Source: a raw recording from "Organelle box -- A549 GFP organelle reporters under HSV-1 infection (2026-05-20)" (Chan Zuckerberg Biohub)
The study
Live A549 human lung adenocarcinoma cells, each well carrying one GFP-tagged organelle marker, are left uninfected or infected with mCherry-tagged herpes simplex virus 1 (HSV-1) at MOI 3 and imaged on a spinning-disk confocal.

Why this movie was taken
It is one of 16 infected fields (well B5) for the RPL36 marker, part of a collection covering several organelles; 9 uninfected fields (well A5) are the control. Fields of one well may overlap and are not independent replicates. Four panels show one field. Top left: GFP-RPL36 (ribosome marker), maximum projection, which may not span the cells' whole depth. Top right: label-free phase, one plane. Bottom left: virus mCherry, which fills infected cells, one plane. Bottom right: Hoechst (DNA), one plane. There are 8 frames, at 0, 3, 6, 9, 12, 15, 18 and 21 h after virus was added; 0.349 µm per pixel. Cells can move, divide or detach unseen between frames. Fluorescence is reduced in size and shown at fixed contrast with gamma 0.7; the brightest parts can saturate. Bleaching, drift and focus are not corrected. The field was not chosen for what it shows.

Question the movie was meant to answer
What, if anything, changes in the ribosome marker, virus signal, nuclei and cell shape over 21 h after virus is added?

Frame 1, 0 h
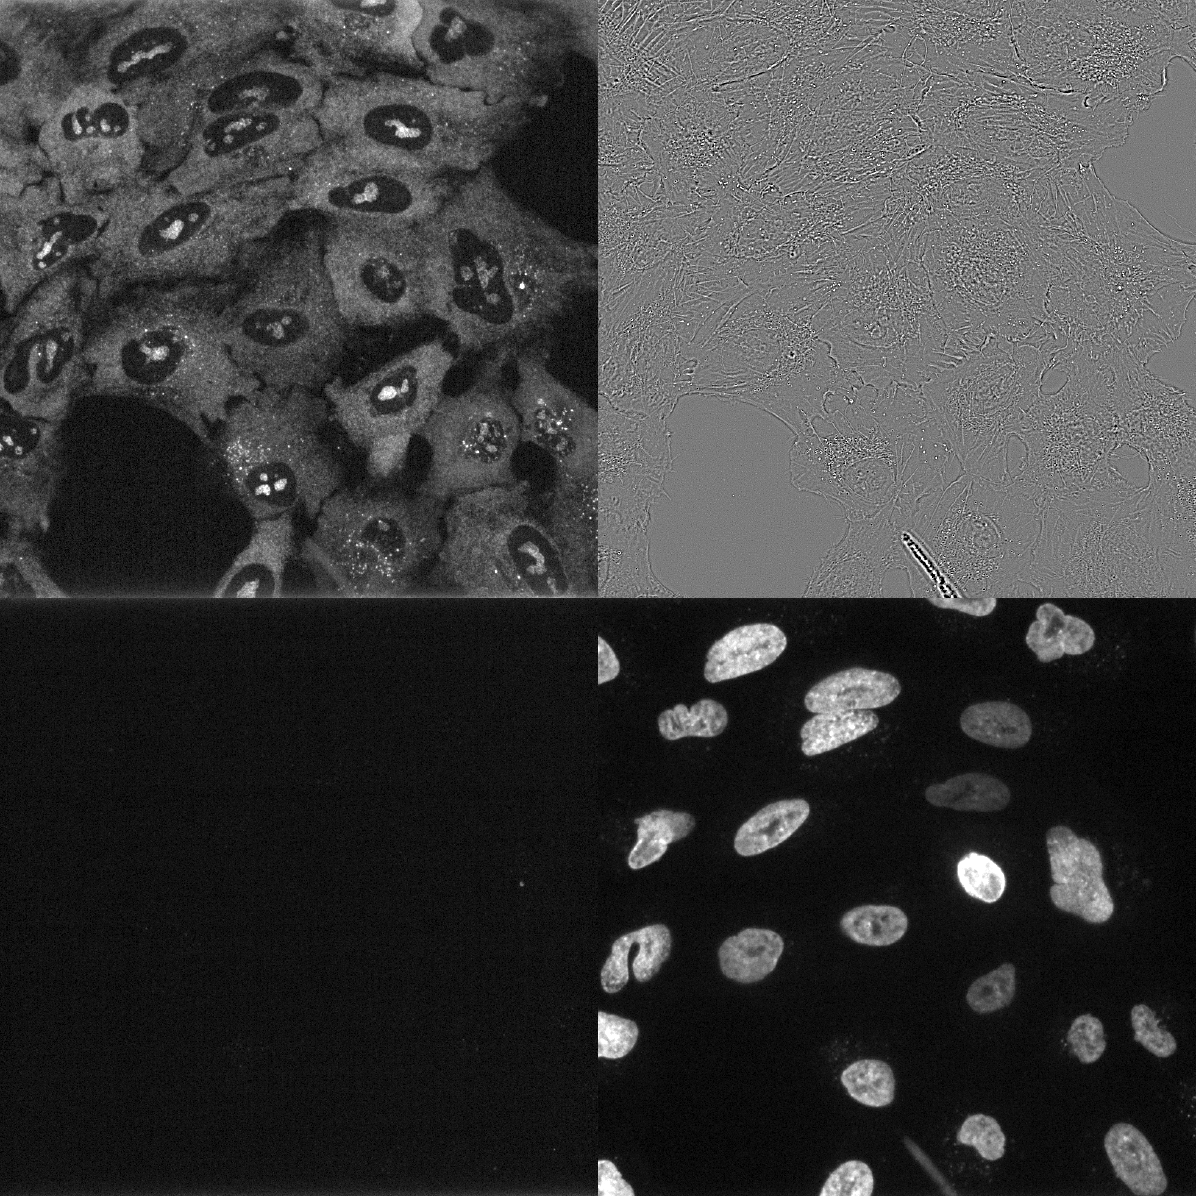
These A549 cells are running normal ribosome production, which HSV-1 will soon have to exploit. RPL36 is a protein of the large ribosomal subunit: it is made in the cytoplasm, imported into the nucleus, assembled onto ribosomal RNA in the nucleolus, and exported in pre-60S particles. GFP-RPL36 shows both ends of that route, with compact, often lobed nucleoli shining inside dark nucleoplasm and a diffuse cytoplasmic pool that is probably mostly ribosomes. The low nucleoplasmic signal suggests that little of the protein lingers in transit. Some cells also carry perinuclear puncta. Many glow weakly in the mCherry channel too, before any virus protein exists, whereas the equally bright nucleoli do not, so a good share are probably autofluorescent granules such as lysosomes rather than RPL36.

Hoechst shows interphase nuclei with textured chromatin and dim areas where nucleoli exclude DNA. Several are folded or lobed, so irregular nuclear shape predates any viral effect here. The cells lie flat and spread, with fibrous, stress-fibre-like texture in phase and open gaps in the sheet.

No cell makes detectable viral mCherry, as expected before viral gene expression. In other work, HSV-1 builds replication compartments in the nucleus, displaces chromatin, alters nucleoli, and degrades host mRNA while keeping ribosomes translating viral messages. The experiment tests whether RPL36 distribution, nuclei and cell shape change as mCherry appears.

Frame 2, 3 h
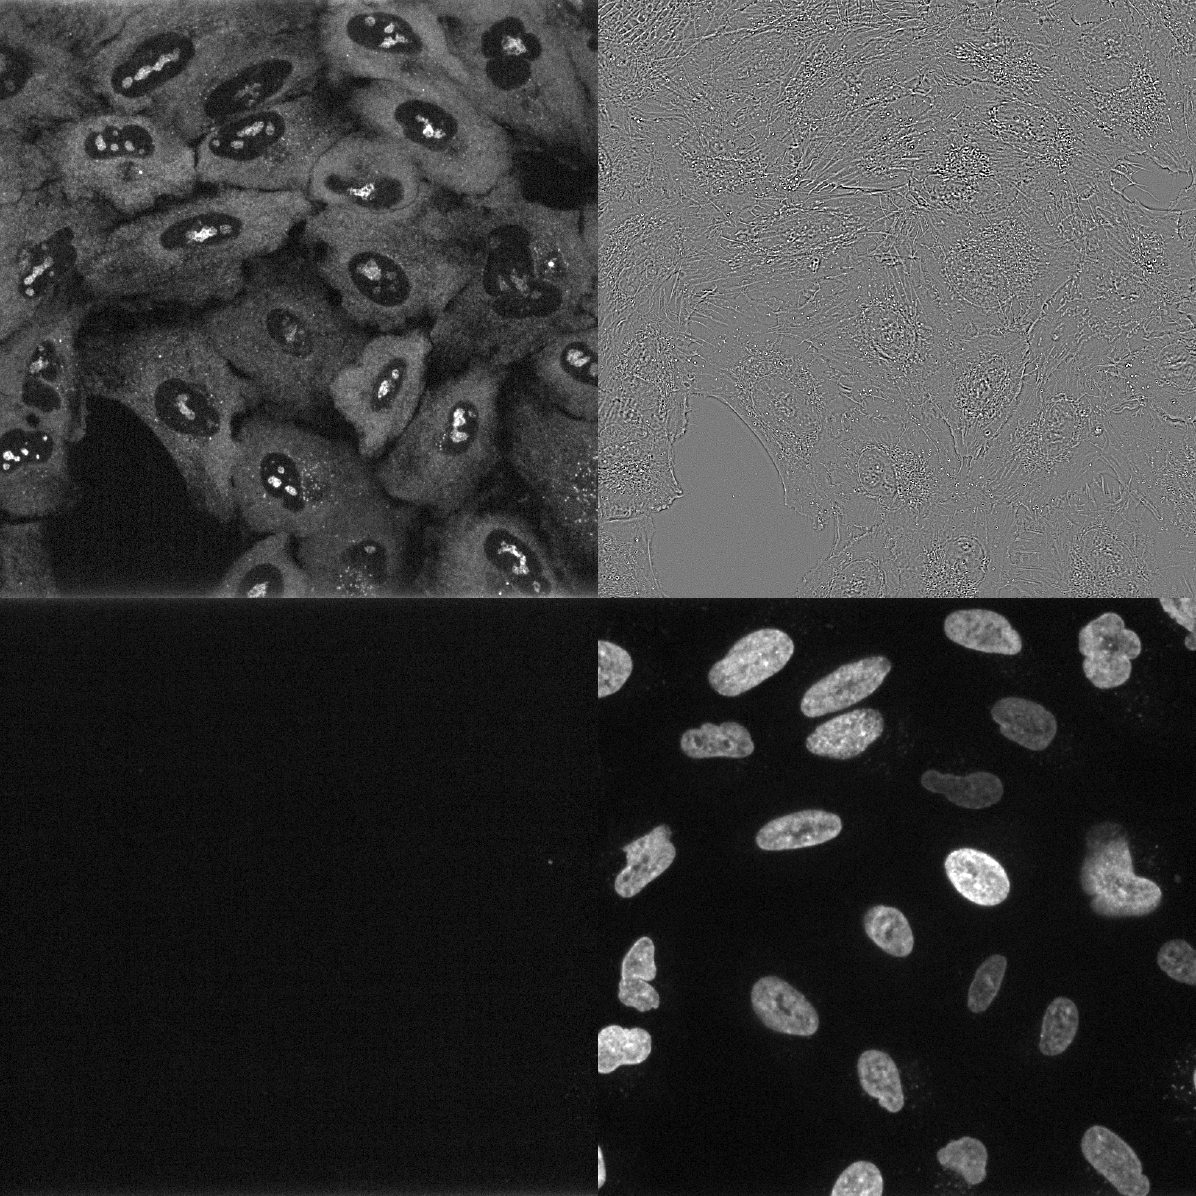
The cells still behave like an uninfected, motile epithelial sheet, and ribosome assembly looks intact. GFP-RPL36 remains concentrated in compact or lobed nucleoli within dark nucleoplasm, above a diffuse cytoplasmic pool, so neither end of the assembly route has visibly changed. Chromatin stays textured and fills the nuclei, with no cleared compartments or marginated DNA.

Viral mCherry is still undetectable. This does not show that the cells are uninfected: in other work, HSV-1 genomes reach nuclei and immediate-early genes are active by this time, but a fluorescent reporter must also be made, mature and accumulate.

What did change is probably ordinary motility. Cells have advanced into the right-hand gap and shifted against one another, while several nuclei have turned or refolded. One compact, very bright nucleus has broadened and dimmed slightly, and its nucleoli are now clearer. That cell probably flattened, perhaps after an earlier division, though a focus shift could contribute.

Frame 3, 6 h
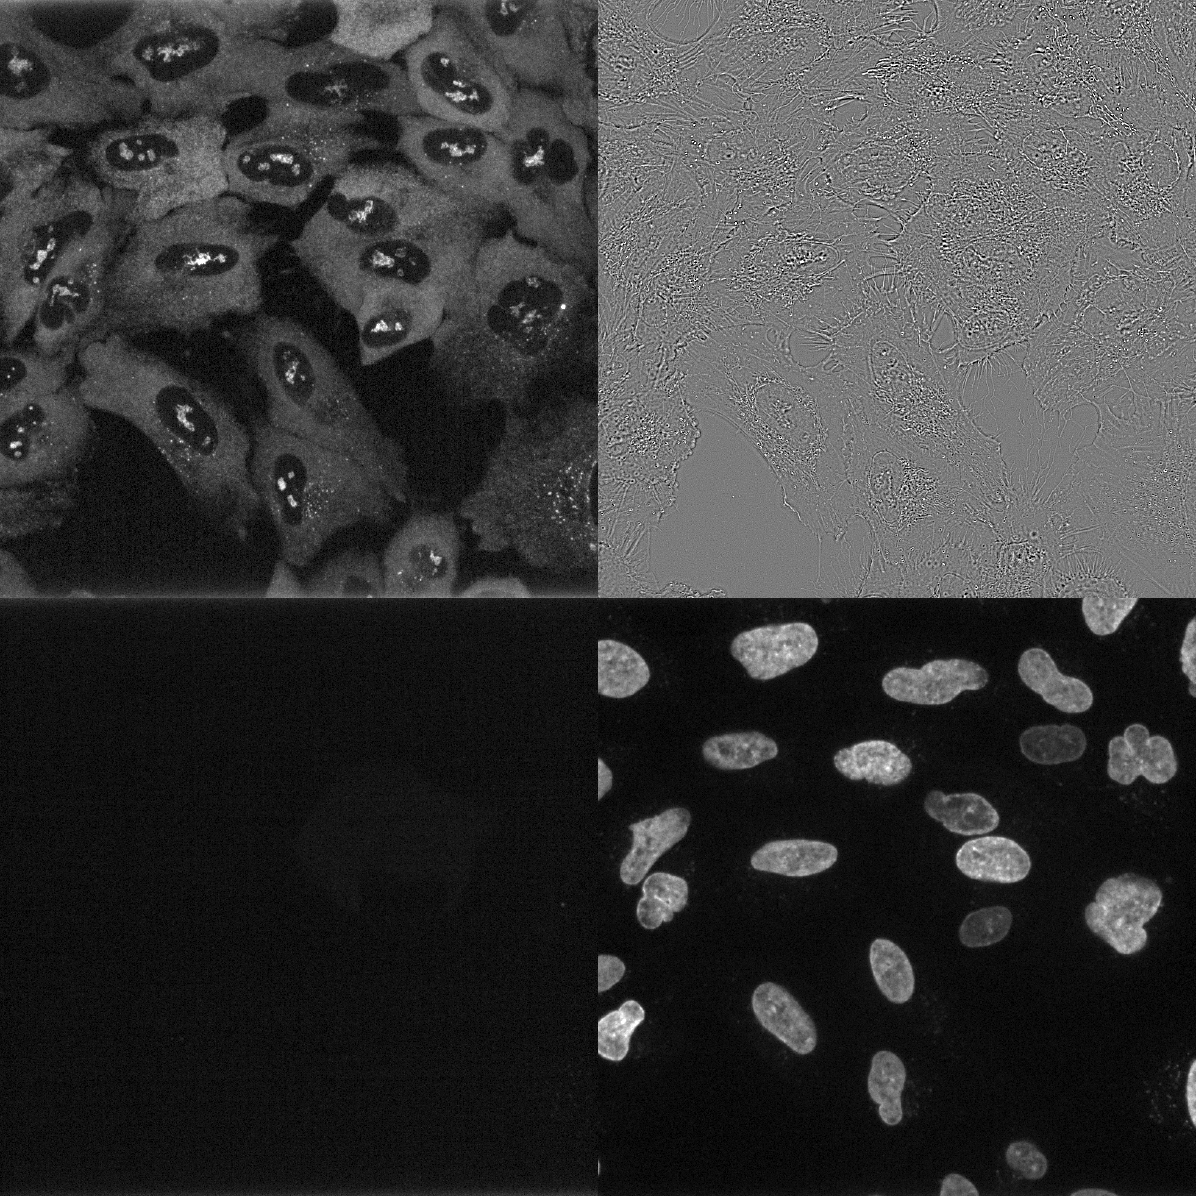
The virus has probably begun expressing its genes at a detectable level: very faint mCherry now fills one central territory, while the rest of the field stays at background. Weak signal elsewhere may simply mean reporter below detection.

That territory holds two nuclei, the folded one and its brighter neighbour. At 3 h each sat in its own cell body, with a clear RPL36 seam around the folded nucleus's cell. The seam is now gone, RPL36-bearing cytoplasm runs between the nuclei and the faint mCherry is even across both, so the two cells have probably fused, though unlabelled membranes leave overlap possible. A third nearby nucleus lies in a notch that mCherry does not enter, so it belongs to a separate cell. In the folded nucleus, Hoechst now traces a sharper rim around a paler interior, possibly early chromatin displacement by viral replication compartments, though focal plane could contribute. Faint rims in mCherry-dark nuclei carry little weight, since uninfected nuclei can show them too.

Ribosome assembly sites persist, with RPL36 still concentrated in nucleoli and no clear nucleoplasmic spill. The sheet has begun to loosen: gaps widened between cells, and fine, retraction-like fibres fringe the central group. Uninfected cells spread and closed their gaps over the same hours, so infection is the likelier cause, although only one control well was compared.

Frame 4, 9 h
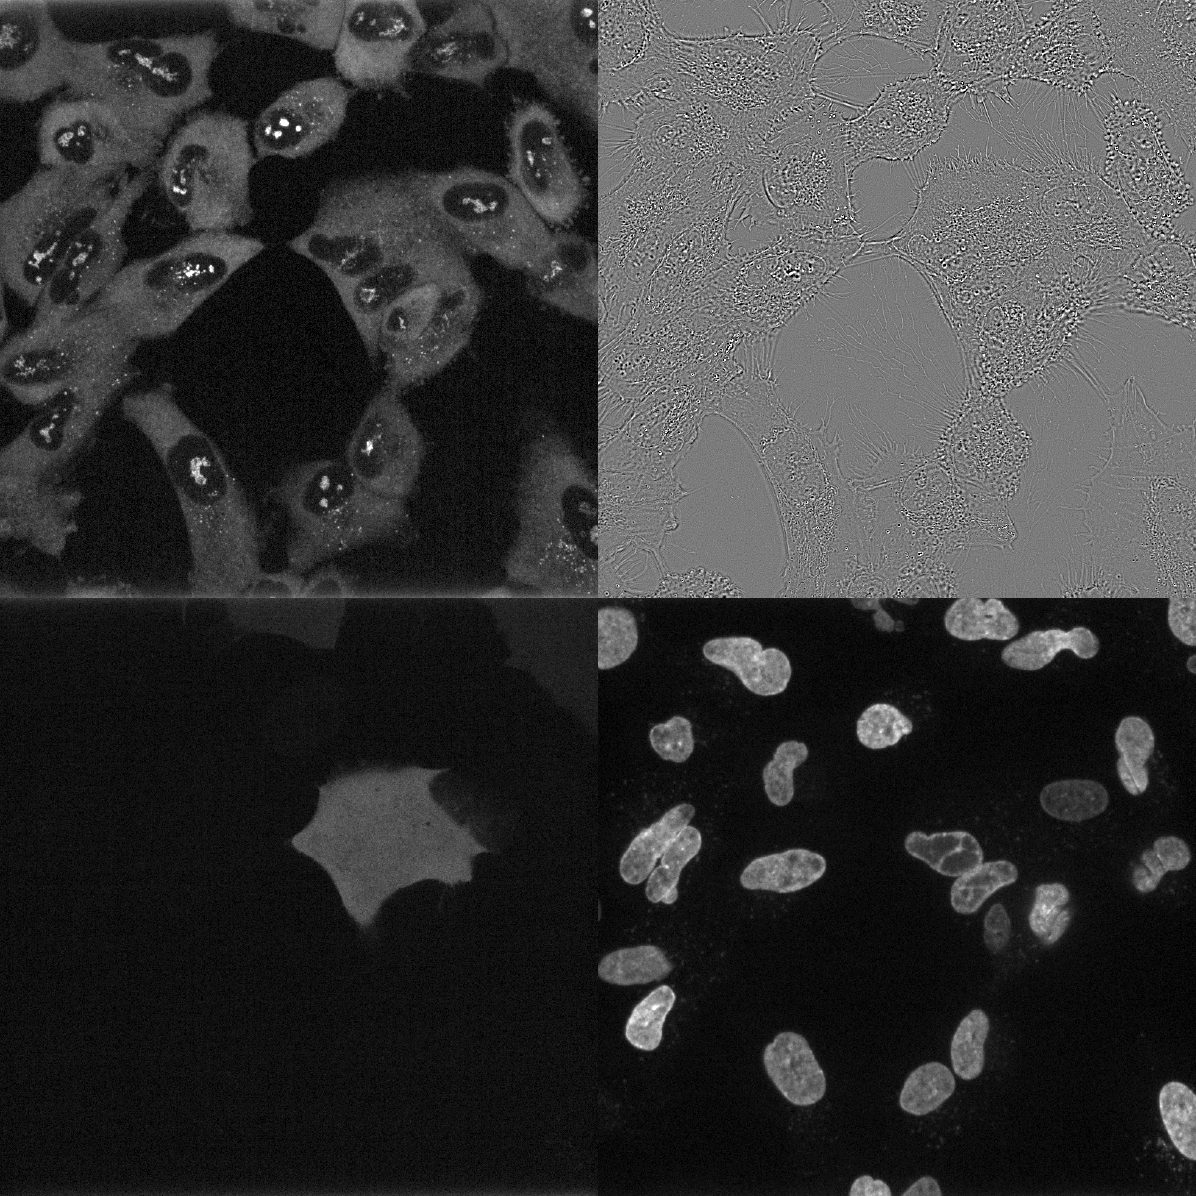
The central cell body has moved into strong viral gene expression: its mCherry rose from barely visible to bright within 3 h, while most neighbours remain near background. Weaker signal now marks cells at the upper edge and upper right. The signal is even, sharply bounded and uninterrupted between two nuclei. Their Hoechst brightness, more than sevenfold apart at 3 h, is now nearly equal, which also fits nuclei sharing one cytoplasm. A syncytium formed from two cells between 3 and 6 h is therefore the best reading.

Those two nuclei now confine their DNA to a rim and thin internal partitions around large pale chambers. This strengthens the case for viral replication compartments displacing host chromatin, although no viral DNA or protein is labelled specifically. Their nucleolar RPL36 has dimmed relative to neighbours, suggesting disturbed nucleoli or reduced ribosome assembly, while cytoplasmic RPL36 persists, probably in existing ribosomes.

Cells have retracted across the field, leaving fine adhesion fibres over wider gaps; cell cover has dropped from about 81 to 62 % in 3 h. mCherry-dim cells retract too. Uninfected sheets keep closing over this time, so infection still below detection, or signals from infected neighbours, explains this better than ordinary contraction.

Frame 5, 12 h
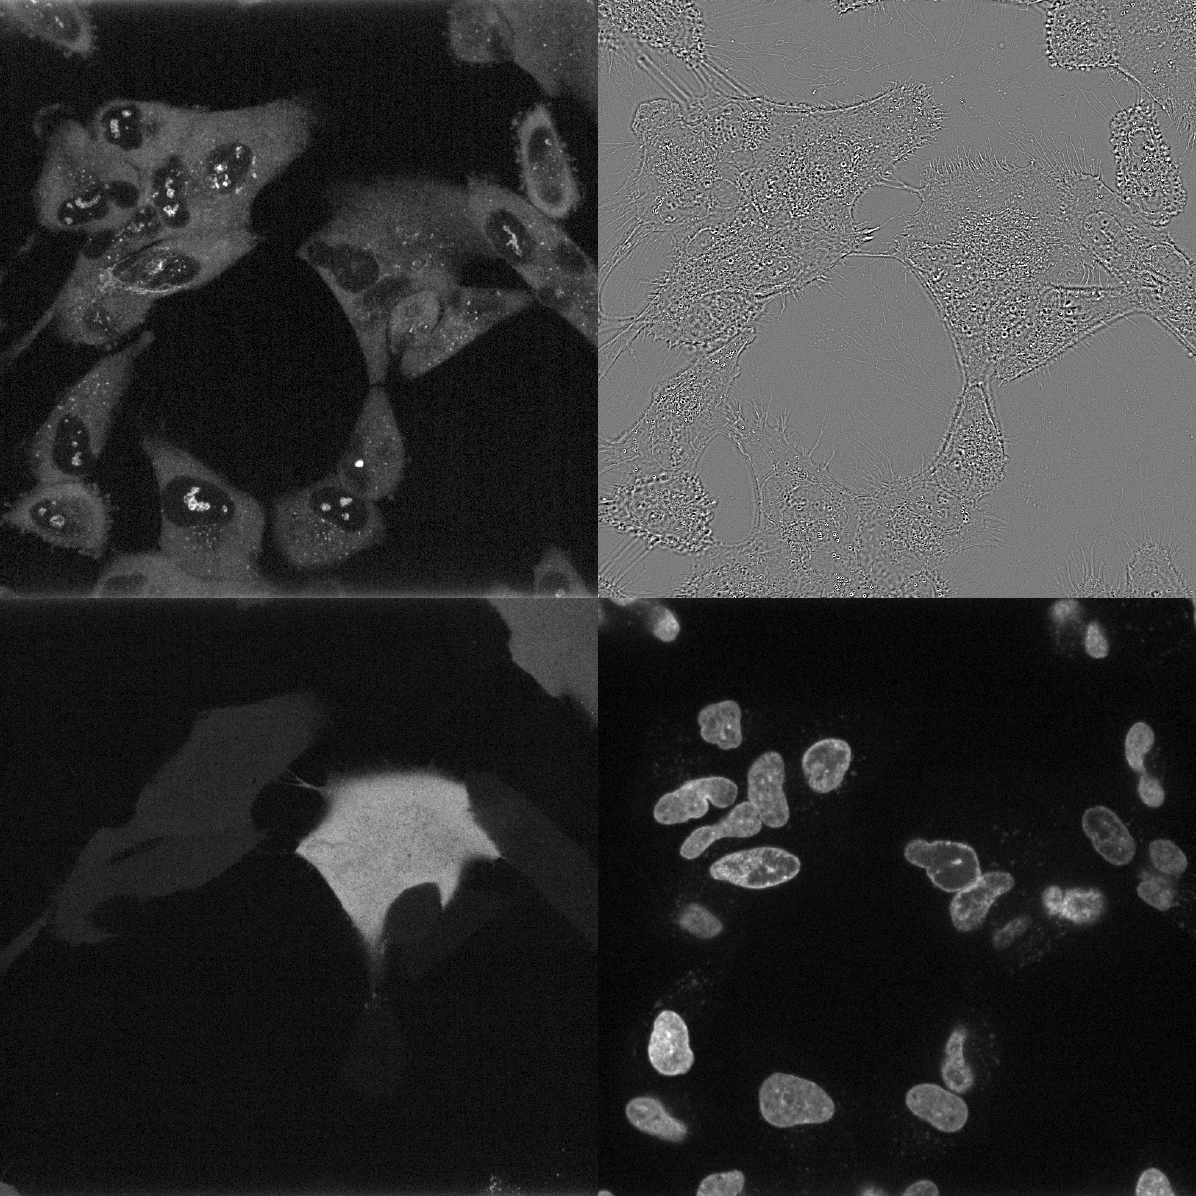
Infection is now advancing through the field, but out of step between cells. The central body makes still more mCherry, the upper-right cell has brightened, and faint signal now reaches a group on the left, some right-hand neighbours and, just above background, the cell tethered below the centre. This staggering could reflect different genome doses or start times; later spread between cells cannot be excluded.

In the central body, one nucleus has lost most of its DNA partitions, leaving a broad pale chamber with a marginal rim and a small bright spot, as expected if replication compartments are merging. Its nucleolar RPL36 foci are no longer evident while cytoplasmic RPL36 persists, so subunit assembly has probably failed or dispersed while existing ribosomes remain. Within the faint left group, one elongated nucleus now shows pale chambers and another a sharper rim, yet both keep nucleolar RPL36. Chromatin displacement may therefore precede nucleolar loss. Around that elongated nucleus, GFP-RPL36 also forms a bright perinuclear mesh, possibly ribosomes on rearranged endoplasmic reticulum, although no membrane is labelled.

mCherry still drops sharply at the indented neighbour, which is now faintly positive itself, so it is a separate cell starting its own viral expression. The sheet has opened further as cells clustered or left.

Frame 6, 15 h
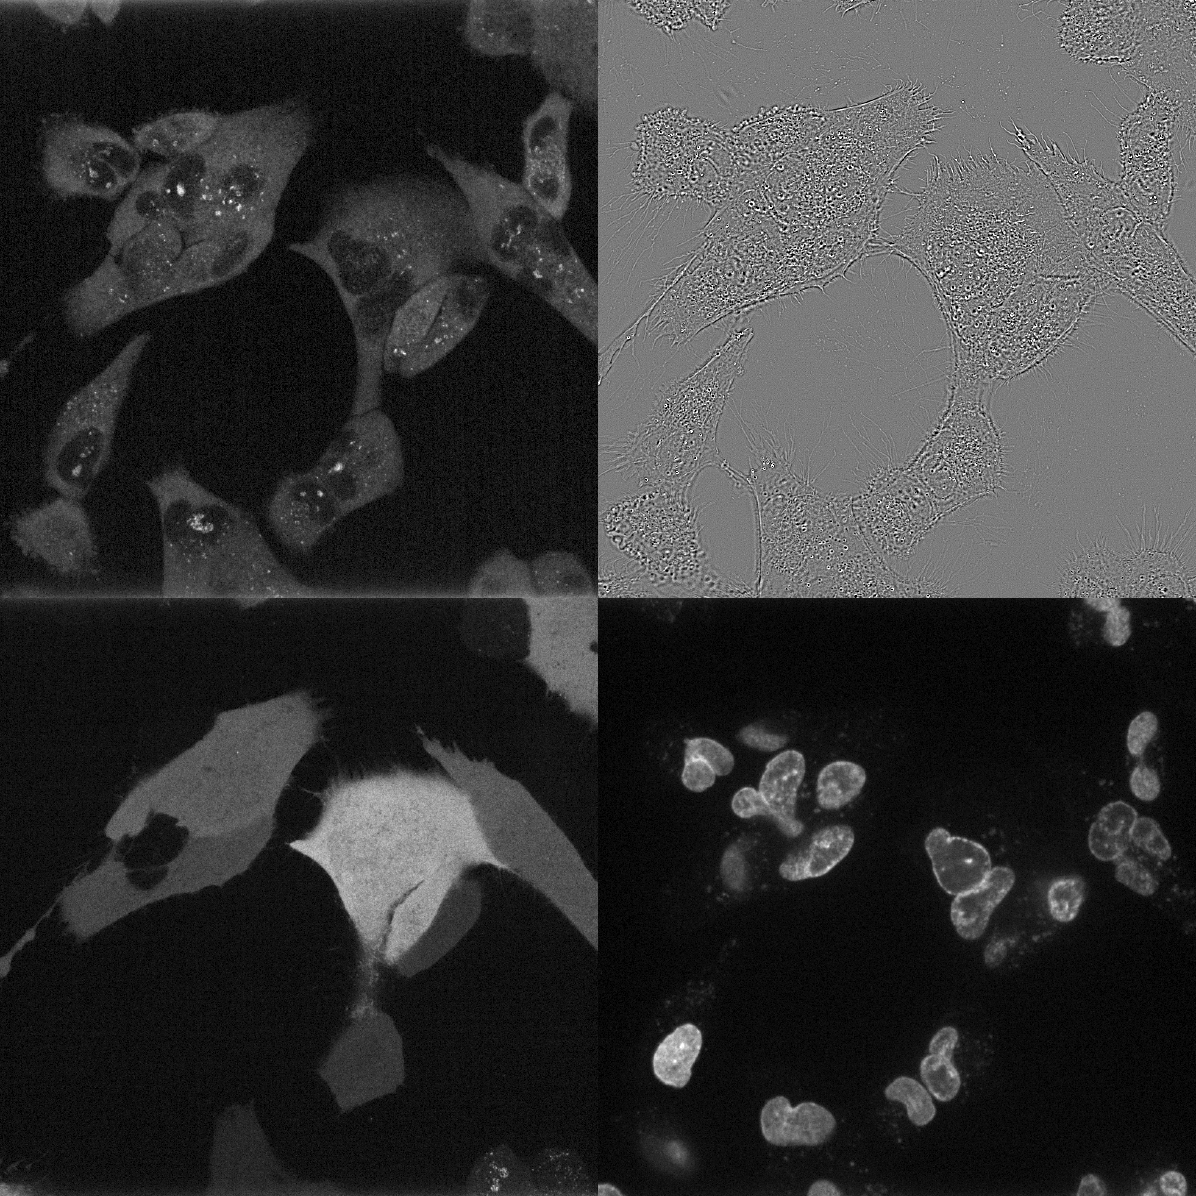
Viral gene expression is now detectable in most cell bodies near the centre, still out of step. mCherry climbs steeply in the left group, the right-hand cell and the cell tethered below the central one, and newly marks, faintly, one at the lower edge. Some neighbours stay dark, including cells beside the left group and a rounded one nestled within it.

The indented neighbour has gone from faint to nearly as bright as the central body in 3 h, as steep a rise as the central body made earlier. A narrow cleft still divides them, and RPL36 outlines the neighbour as a separate lens-shaped cell, so its own viral expression is the simplest explanation. Because the two are now almost equally bright, partial fusion or overlap beyond the cleft cannot be ruled out.

Chromatin rims and pale chambers now appear in right-hand and lower nuclei, so probable replication compartments follow the reporter outward. Nucleolar RPL36 has fallen sharply in the left group and right-hand cell while cytoplasmic signal persists, strengthening the case that new subunit assembly fails while existing ribosomes remain. Some mCherry-dark cells show weaker nucleoli too, so early infection, focus or bleaching could contribute.

